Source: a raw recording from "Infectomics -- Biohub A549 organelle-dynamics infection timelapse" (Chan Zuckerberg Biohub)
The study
The archive films live A549 human lung adenocarcinoma cells carrying fluorescent reporters, uninfected or infected with a flavivirus, on a combined label-free and light-sheet microscope, to follow organelles over time. With this marker there are 30 dengue fields (five wells) and 6 uninfected fields (one well).

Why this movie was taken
It is one field of that collection, not chosen for what it shows. Label: dengue virus, MOI 5, well C3. Row C wells look unlike row D whatever their label, so an unrecorded treatment is possible. Left: fluorescence, green = SEC61B (endoplasmic reticulum), magenta = pAL40 (viral infection reporter). From general knowledge, not the record, such sensors are ER-anchored and move into the nucleus once cut by the viral protease. Right: label-free phase of the same field, one plane. 0.227 µm per pixel; 67 frames, 30 min apart, 3 to 36 h after infection (taking the archive's 'hours post perturbation' as the first frame). Fluorescence is a projection that may not span the whole cell depth, at gamma 0.7 and fixed contrast; the brightest parts can saturate. Bleaching, drift and focus are uncorrected. Fields of one well can overlap.

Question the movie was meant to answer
Do the ER marker, the infection reporter and the cells' shape, number or position change over these hours, and if so when and in which cells?

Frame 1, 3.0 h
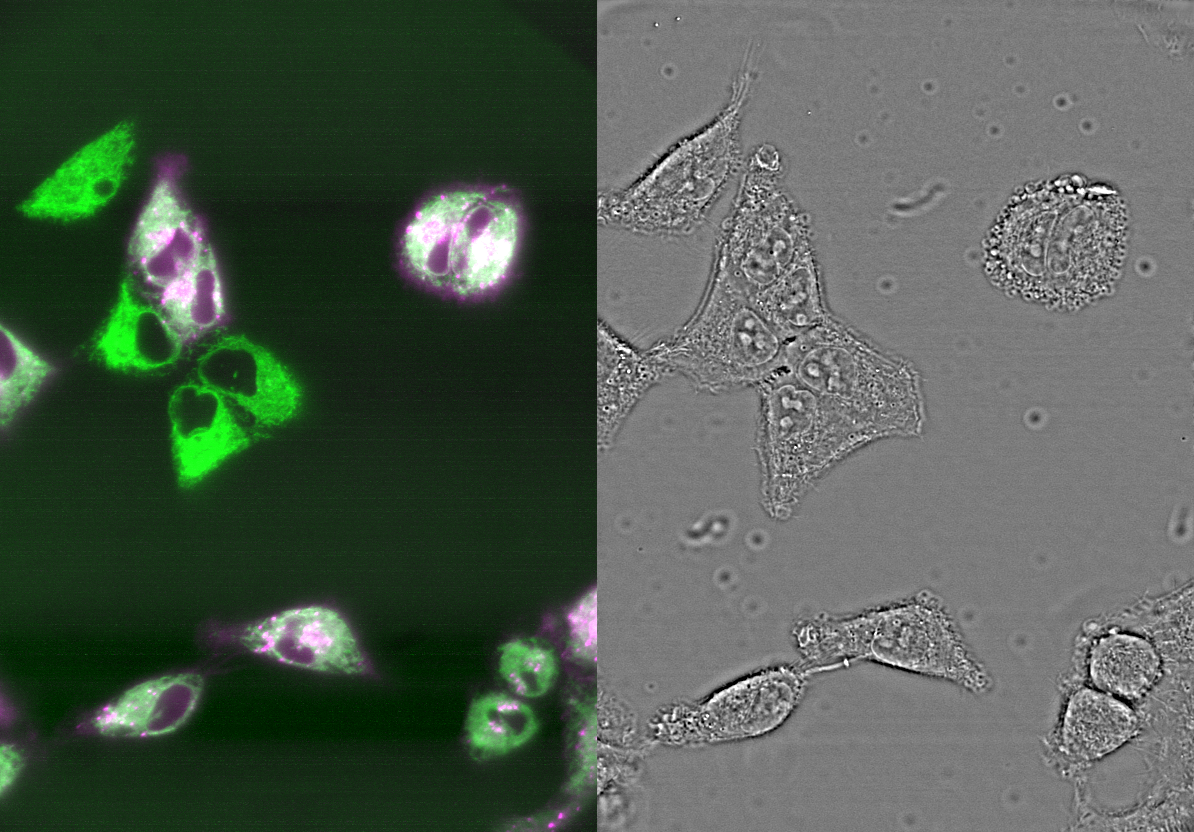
These A549 lung epithelial cells carry SEC61B, a subunit of the ER's protein-translocation channel, so the marker traces the membrane where secretory proteins enter the ER. Dengue depends on that same membrane: in other work its genome is translated there as a polyprotein, its NS2B-NS3 protease cuts it, and replication compartments form by remodelling the ER. If pAL40 is the usual ER-anchored sensor, cleavage would release its fluorescent part into the nucleus, so the test is whether nuclear signal overtakes cytoplasmic signal.

At 3 h the ER looks intact, a dense perinuclear mass thinning to a reticulum, with a continuous nuclear envelope around dark nuclei. The cells are sparse and mostly spread or spindle-shaped, with clear nucleoli in phase. A compact pair sits apart with a vesicle-rich margin, and two small rounded cells lie side by side, possibly recent daughters.

Reporter expression is mosaic. Four cells, three of them in the central cluster, show SEC61B with almost no pAL40, so they could be infected without reporting it. In expressing cells pAL40 overlaps the ER and forms bright puncta, while their nuclei hold a weaker haze. That haze may be baseline leakage or out-of-focus light, so it is not yet evidence of protease activity.

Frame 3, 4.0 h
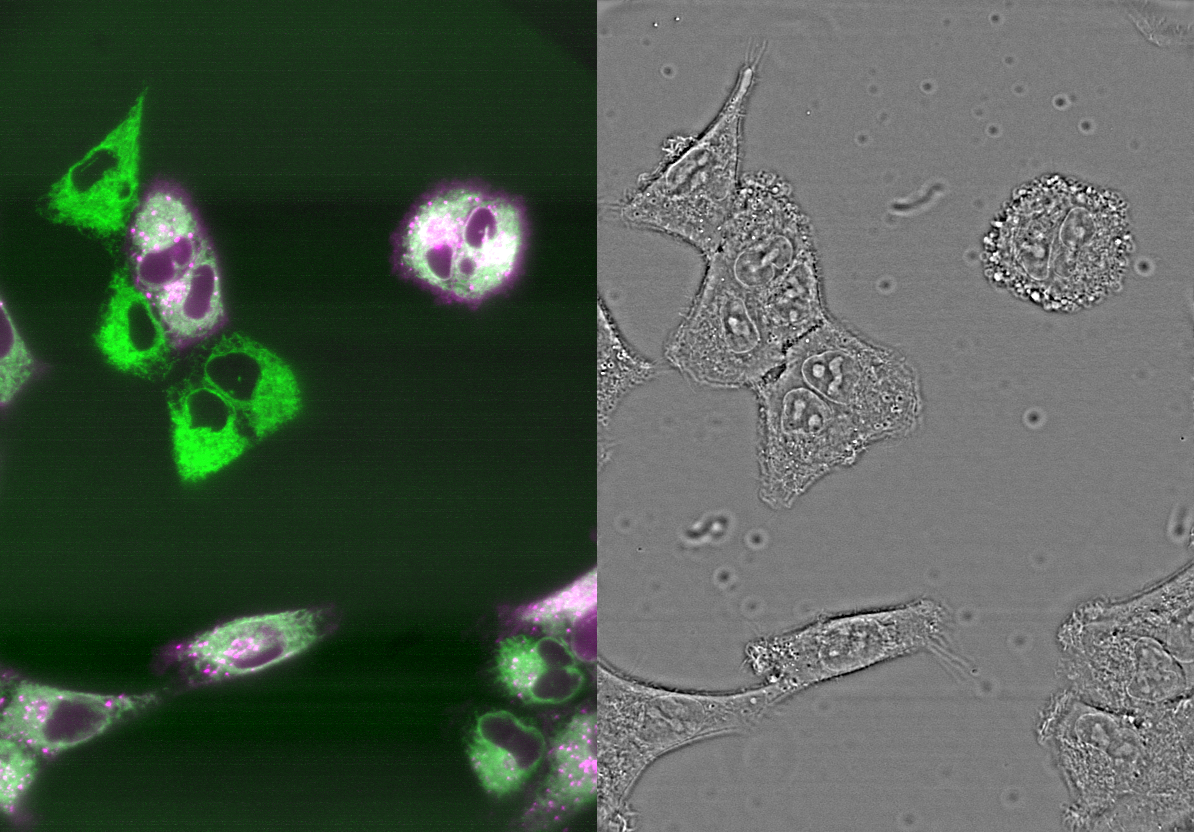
The two rounded cells are probably finishing division. By 3.5 h they have flattened side by side, and their small, irregular nuclear spaces have opened into large, dark, partly lobed nuclei ringed by SEC61B. This fits daughters re-adhering while their nuclei swell and ER rewraps them, and it strengthens the earlier guess, although mitosis itself was not seen.

Elsewhere the cells are migrating. The two spindle cells near the lower edge shift the same way, one spreading broadly at its front and the other trailing fine retraction fibres. The upper SEC61B-only cell now touches the central cluster, its narrow tail still anchored. The ER stretches with each cell and stays reticular, without collapse or large new aggregates.

pAL40 has not moved into nuclei: the puncta in the spindle cells redistribute through the cytoplasm, perhaps as endosomes or lysosomes, while the nuclei remain dimmer. At 4 h after infection little protease would be expected, so this does not show the cells are uninfected.

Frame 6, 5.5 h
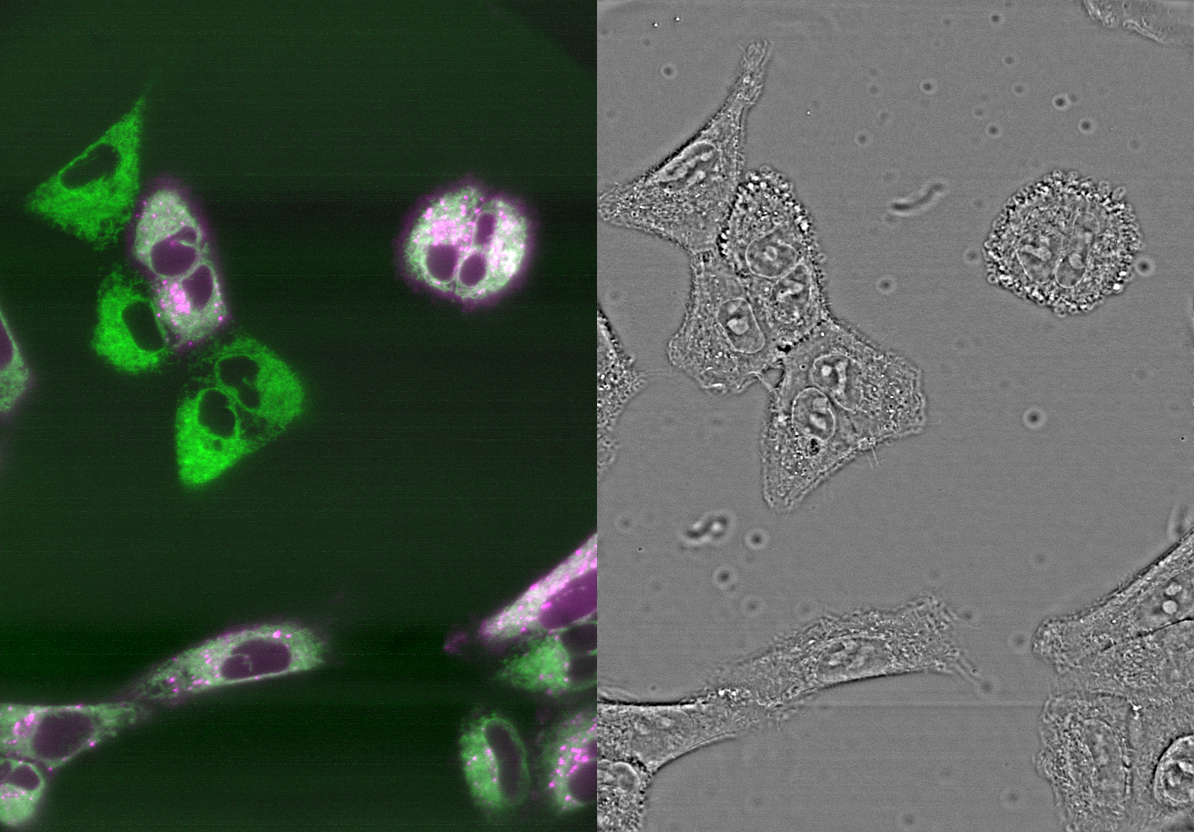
The cells are still moving and reshaping, and the ER network keeps its form, with no sign yet that infection has altered it. The probable daughters keep flattening and drift apart: the lower one is now a broad, polygonal cell with an elongated nucleus and most of its ER massed on one side. Beside them, a strongly expressing cell pushes out a narrow process tipped with pAL40 puncta.

The right-hand spindle cell keeps crawling the way it was going, and its leading end lengthens until it meets its neighbour again by 5.5 h. From 4.5 h onward SEC61B marks a branched line across its nucleus, probably a fold of the nuclear envelope, common in cultured cancer cells, rather than viral remodelling; similar indentations appear in SEC61B-only cells.

In the central cluster, a gap crossed by thin strands opens between two cells around 5 h, then partly closes, suggesting pulling at a contact that stays tethered. SEC61B there is already about a third dimmer than at 3 h. Uninfected cells of the same row dim as early, so bleaching is likelier than ER loss. A few small phase-dark bodies, probably vacuoles, appear beside the nucleus of the lower SEC61B-only cell. No nucleus outshines its cytoplasm, so protease cleavage remains undetected.

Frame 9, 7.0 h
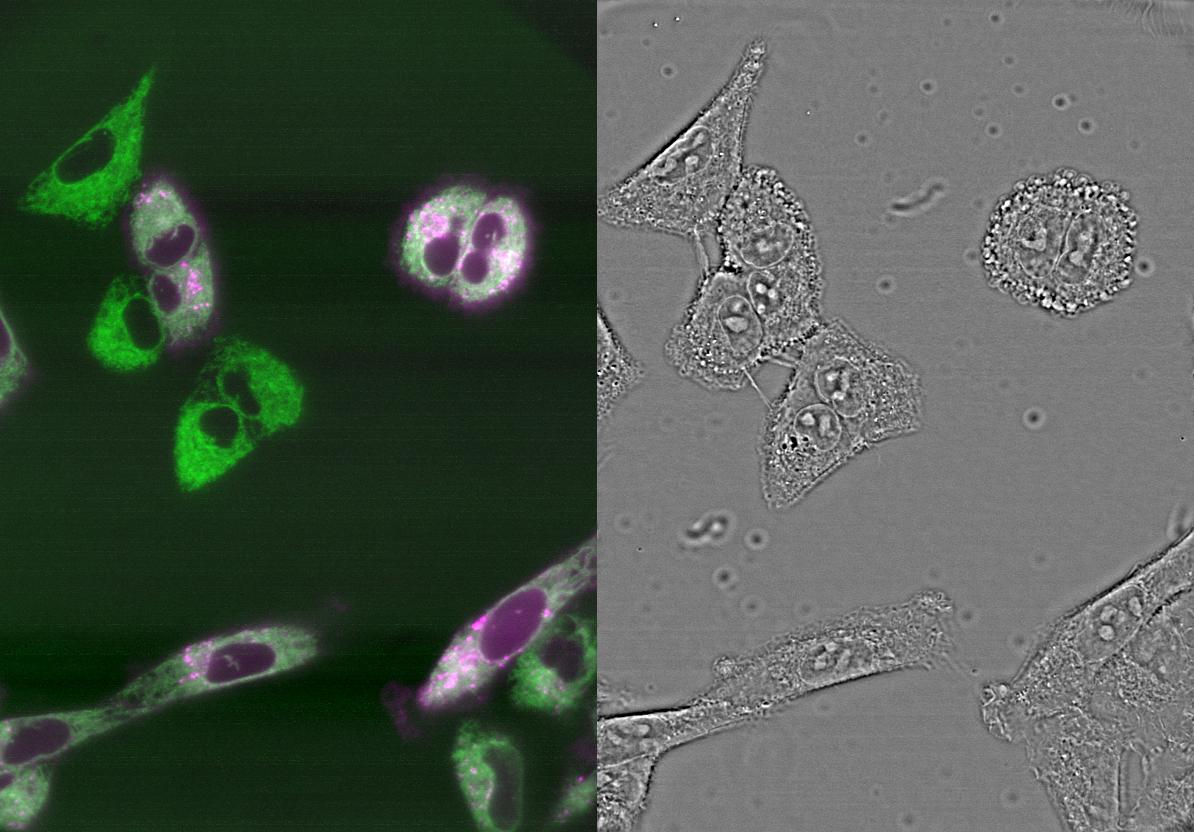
The strongly expressing cell beside the probable daughters is migrating toward the right-hand spindle cell, carrying its nucleus fully into the field. Its "narrow process" noted at 5.5 h now looks like a leading front: it broadens by 6.5 h, with a ruffled tip in phase, then tapers again by 7 h. Actin-driven protrusion probably powers this, with the ER lagging behind.

The ruffle carries faint pAL40 but almost no SEC61B, as does a smaller patch ahead of the spindle cell. So some pAL40 is probably outside the ER, either soluble or at the plasma membrane. A soluble pool could also explain the nuclear haze without viral cleavage. That haze is clear in the migrating cell, but its cytoplasm stays brighter.

In the central cluster, the cells keep contracting apart, leaving contacts drawn into thin tethers. The juxtanuclear pAL40 cluster there disperses by 7 h, suggesting mobile vesicles. In the lower SEC61B-only cell, phase-dark bodies now form a distinct cluster against the nucleus, probably swollen endosomes or macropinosomes; an uninfected well of this row shows similar bodies, so they do not point to dengue. The ER remains reticular, and the spindle cell's nuclear fold persists.

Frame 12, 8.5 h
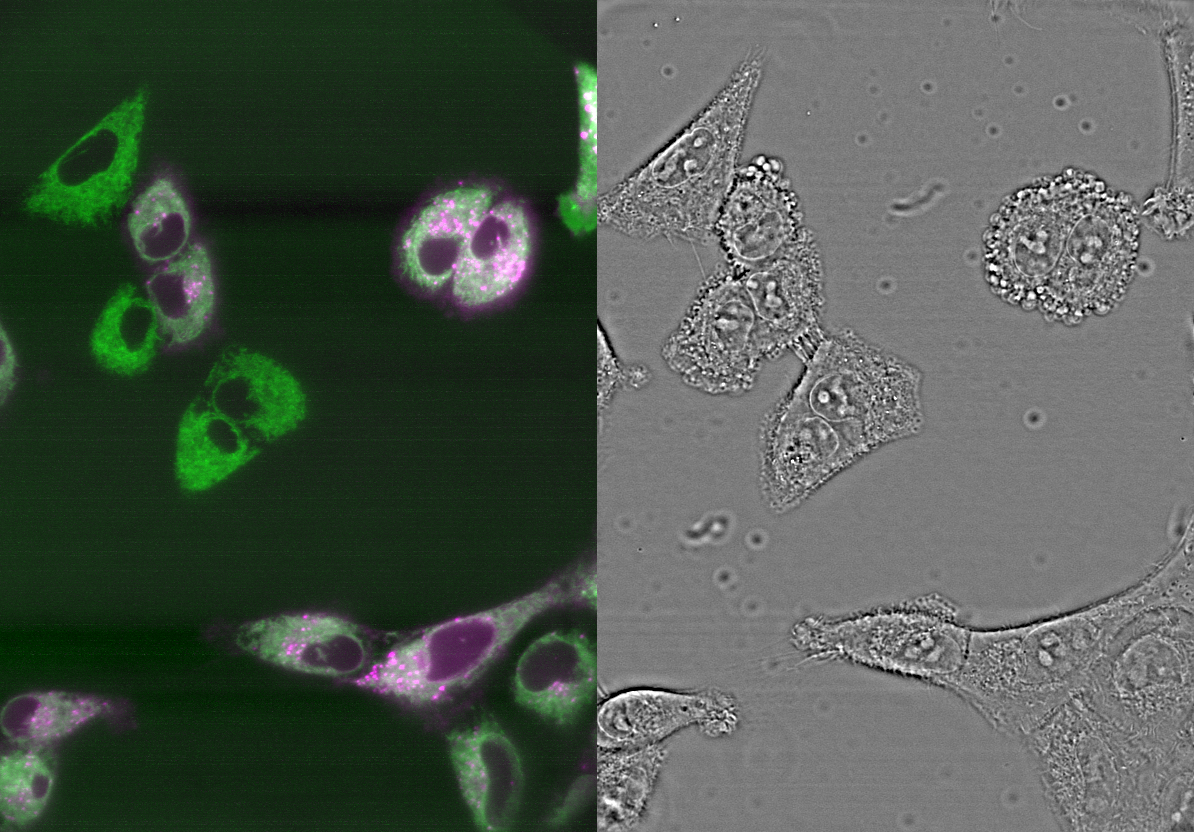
The right-hand spindle cell abruptly lets go at its rear after its front meets the migrating cell, whose ruffled tip touches it by 7.5 h. Within the next half hour its long tail recoils, leaving thin retraction fibres to the neighbour behind, which also shortens. By 8.5 h the fibres to that neighbour are gone, and the former rear carries a ruffle-like tip with faint pAL40. This is probably tension release followed by partial repolarisation, as in contact inhibition of locomotion, though the tail may simply have slipped. The ER condenses with the shortened cell yet keeps its nuclear ring and fold, so the change looks mechanical rather than viral.

In the central cluster, the upper pAL40 cell rounds and gathers blebs or vesicles at its free margin. Its nuclear envelope stays intact, so this does not establish death or mitosis. A bright, elongated SEC61B/pAL40 cell enters beside the compact pair.

pAL40 puncta redistribute, but no nucleus overtakes its cytoplasm.

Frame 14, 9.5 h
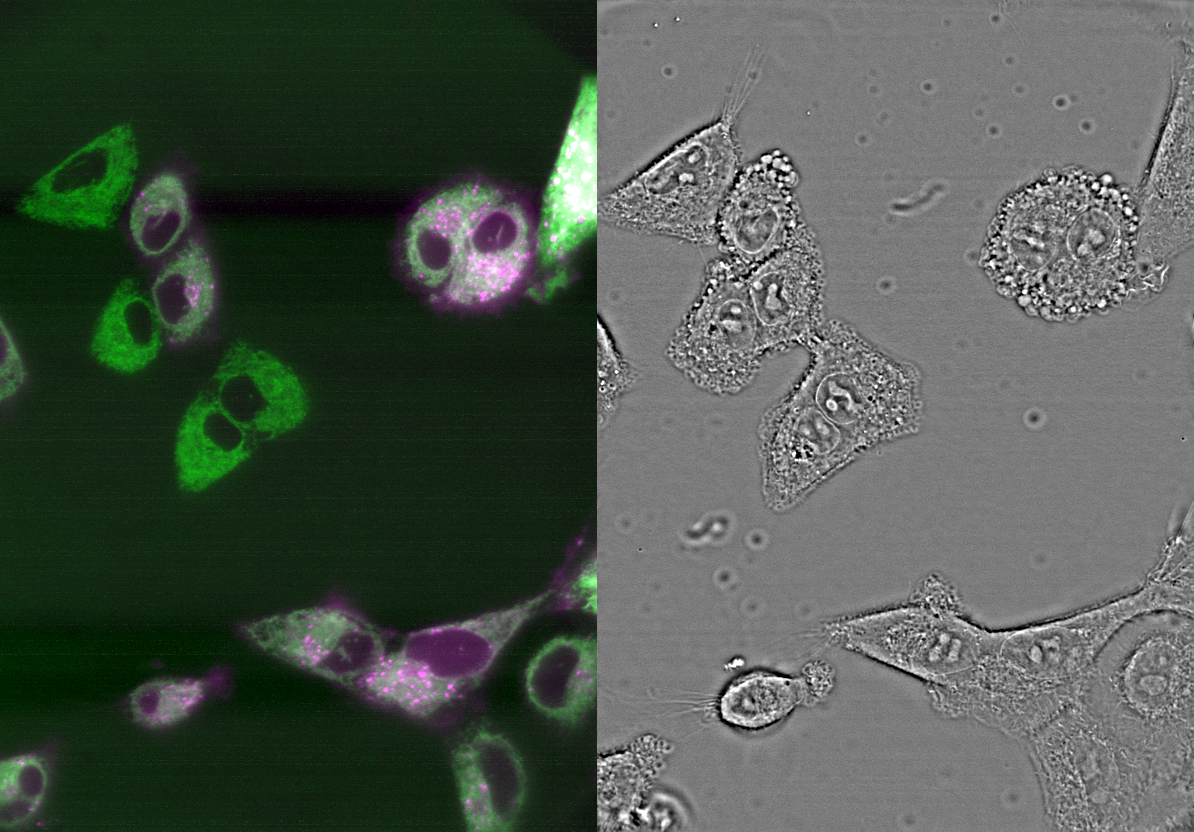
Several cells now give up rear adhesions and shorten, so motility still dominates. The neighbour behind the spindle cell pulls away from the cell beside it by 9.0 h, then contracts into a compact body by 9.5 h, leaving retraction fibres behind. Its front remains a knob of membrane with pAL40 but little SEC61B, so the ER is drawn in with the cell body. Actomyosin contraction and adhesion release probably drive this, and the intact nuclear space argues against reading the rounding as mitosis or death.

The upper SEC61B-only cell's long-anchored tail recoils between 9.0 and 9.5 h, leaving fibres along its former track. The tethers from the central cluster to the lower pair consolidate into one contact. SEC61B in these resident cells has now fallen to about half its 3 h level, yet the cell newly entering beside the compact pair is near saturation. Residents imaged from the start have faded while an arrival has not, which fits bleaching better than loss of ER.

The migrating cell's nuclear pAL40 haze persists without a clear rise, and no nucleus clearly overtakes its cytoplasm, so cleavage remains undetected.

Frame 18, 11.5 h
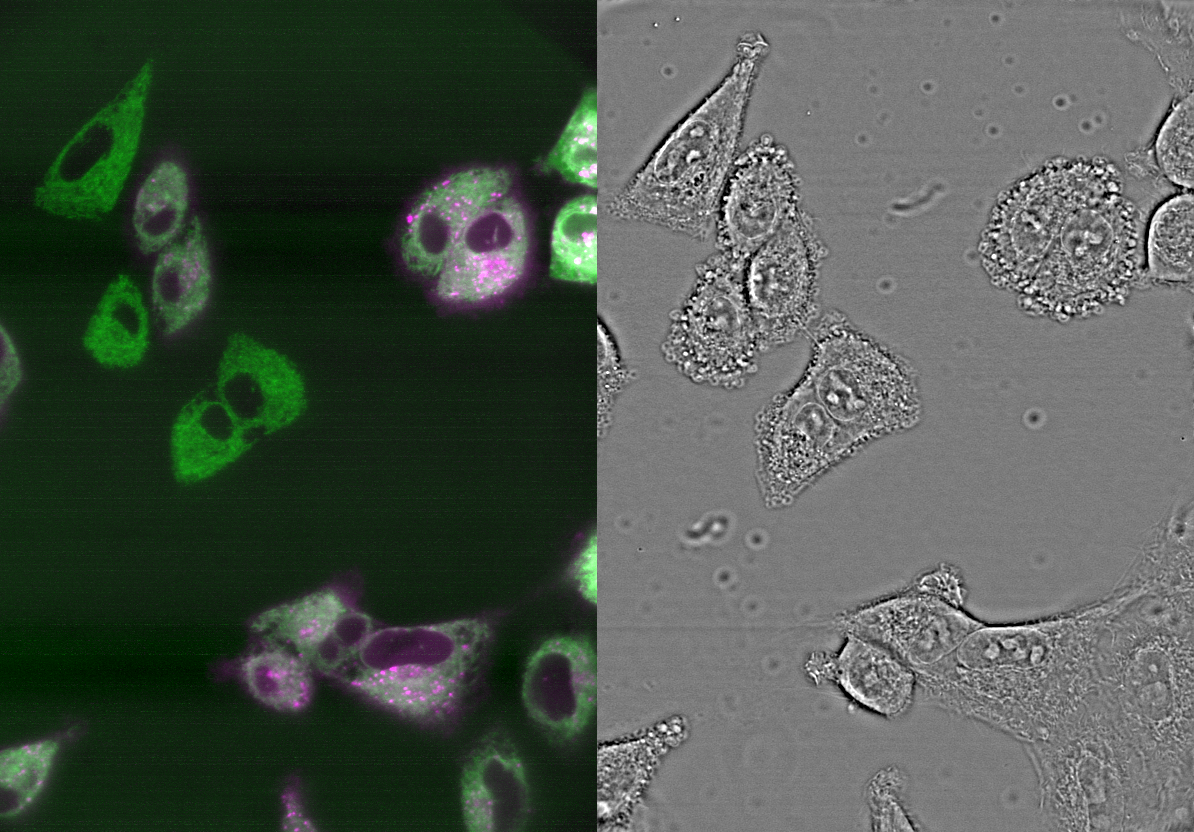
The bright cell beside the compact pair most likely divides. It spreads with a clear nuclear space until 10.5 h, then rounds smoothly by 11.0 h as its ER condenses into coarse patches around an irregular dark region. By 11.5 h two rounded, similarly bright cells lie where there was one. The speed and order fit mitosis and cytokinesis, although chromosomes are unlabelled and much of the cell lies outside the field. If so, this cell could still complete division under these conditions.

The compact neighbour of the spindle cell crawls to it, touching by 10.5 h. By 11.5 h it flattens against it, sheds its trailing fibres and ruffles on the opposite side, so its earlier contraction was reversible. The upper SEC61B-only cell re-extends by 11.0 h along the track of its retraction fibres. A membrane tip leads and ER fills in behind, suggesting protrusion precedes ER entry.

Nuclear pAL40 still does not clearly exceed cytoplasmic signal, so protease cleavage remains undetected.

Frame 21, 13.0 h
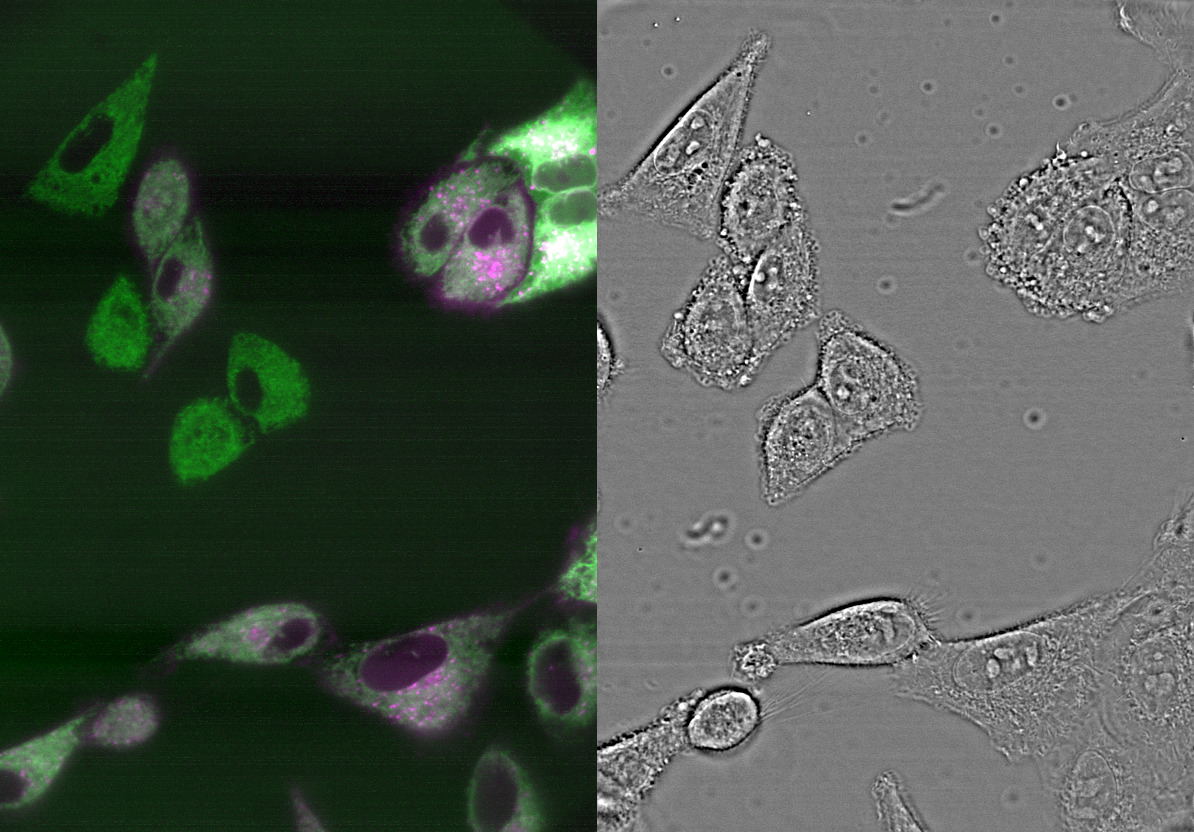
The bright entering cell has completed division, which firms up the earlier guess. Its rounded daughters put out SEC61B-containing blebs or lobes by 12.0 h, flatten by 12.5 h and spread around the compact pair by 13.0 h. Each has a smooth ER-ringed nucleus, with nucleoli in phase, so the nuclear envelope and secretory ER were rebuilt within about 1.5 h.

The spindle cell and its compact neighbour reverse direction and crawl away from the migrating cell. The neighbour pulls off by 12.5 h, trailing retraction fibres, then rounds against another cell by 13.0 h. The pair's earlier adhesion was therefore transient.

Nuclear spaces fill in at 12.5–13.0 h in several central cells, including two expressing SEC61B alone. Phase still shows their nuclei, so this is probably ER above or below the nucleus, from a changed cell height or sampled depth, and not pAL40 entry. Where nuclei stay clear, pAL40 remains brighter in the cytoplasm; cleavage is still undetected.

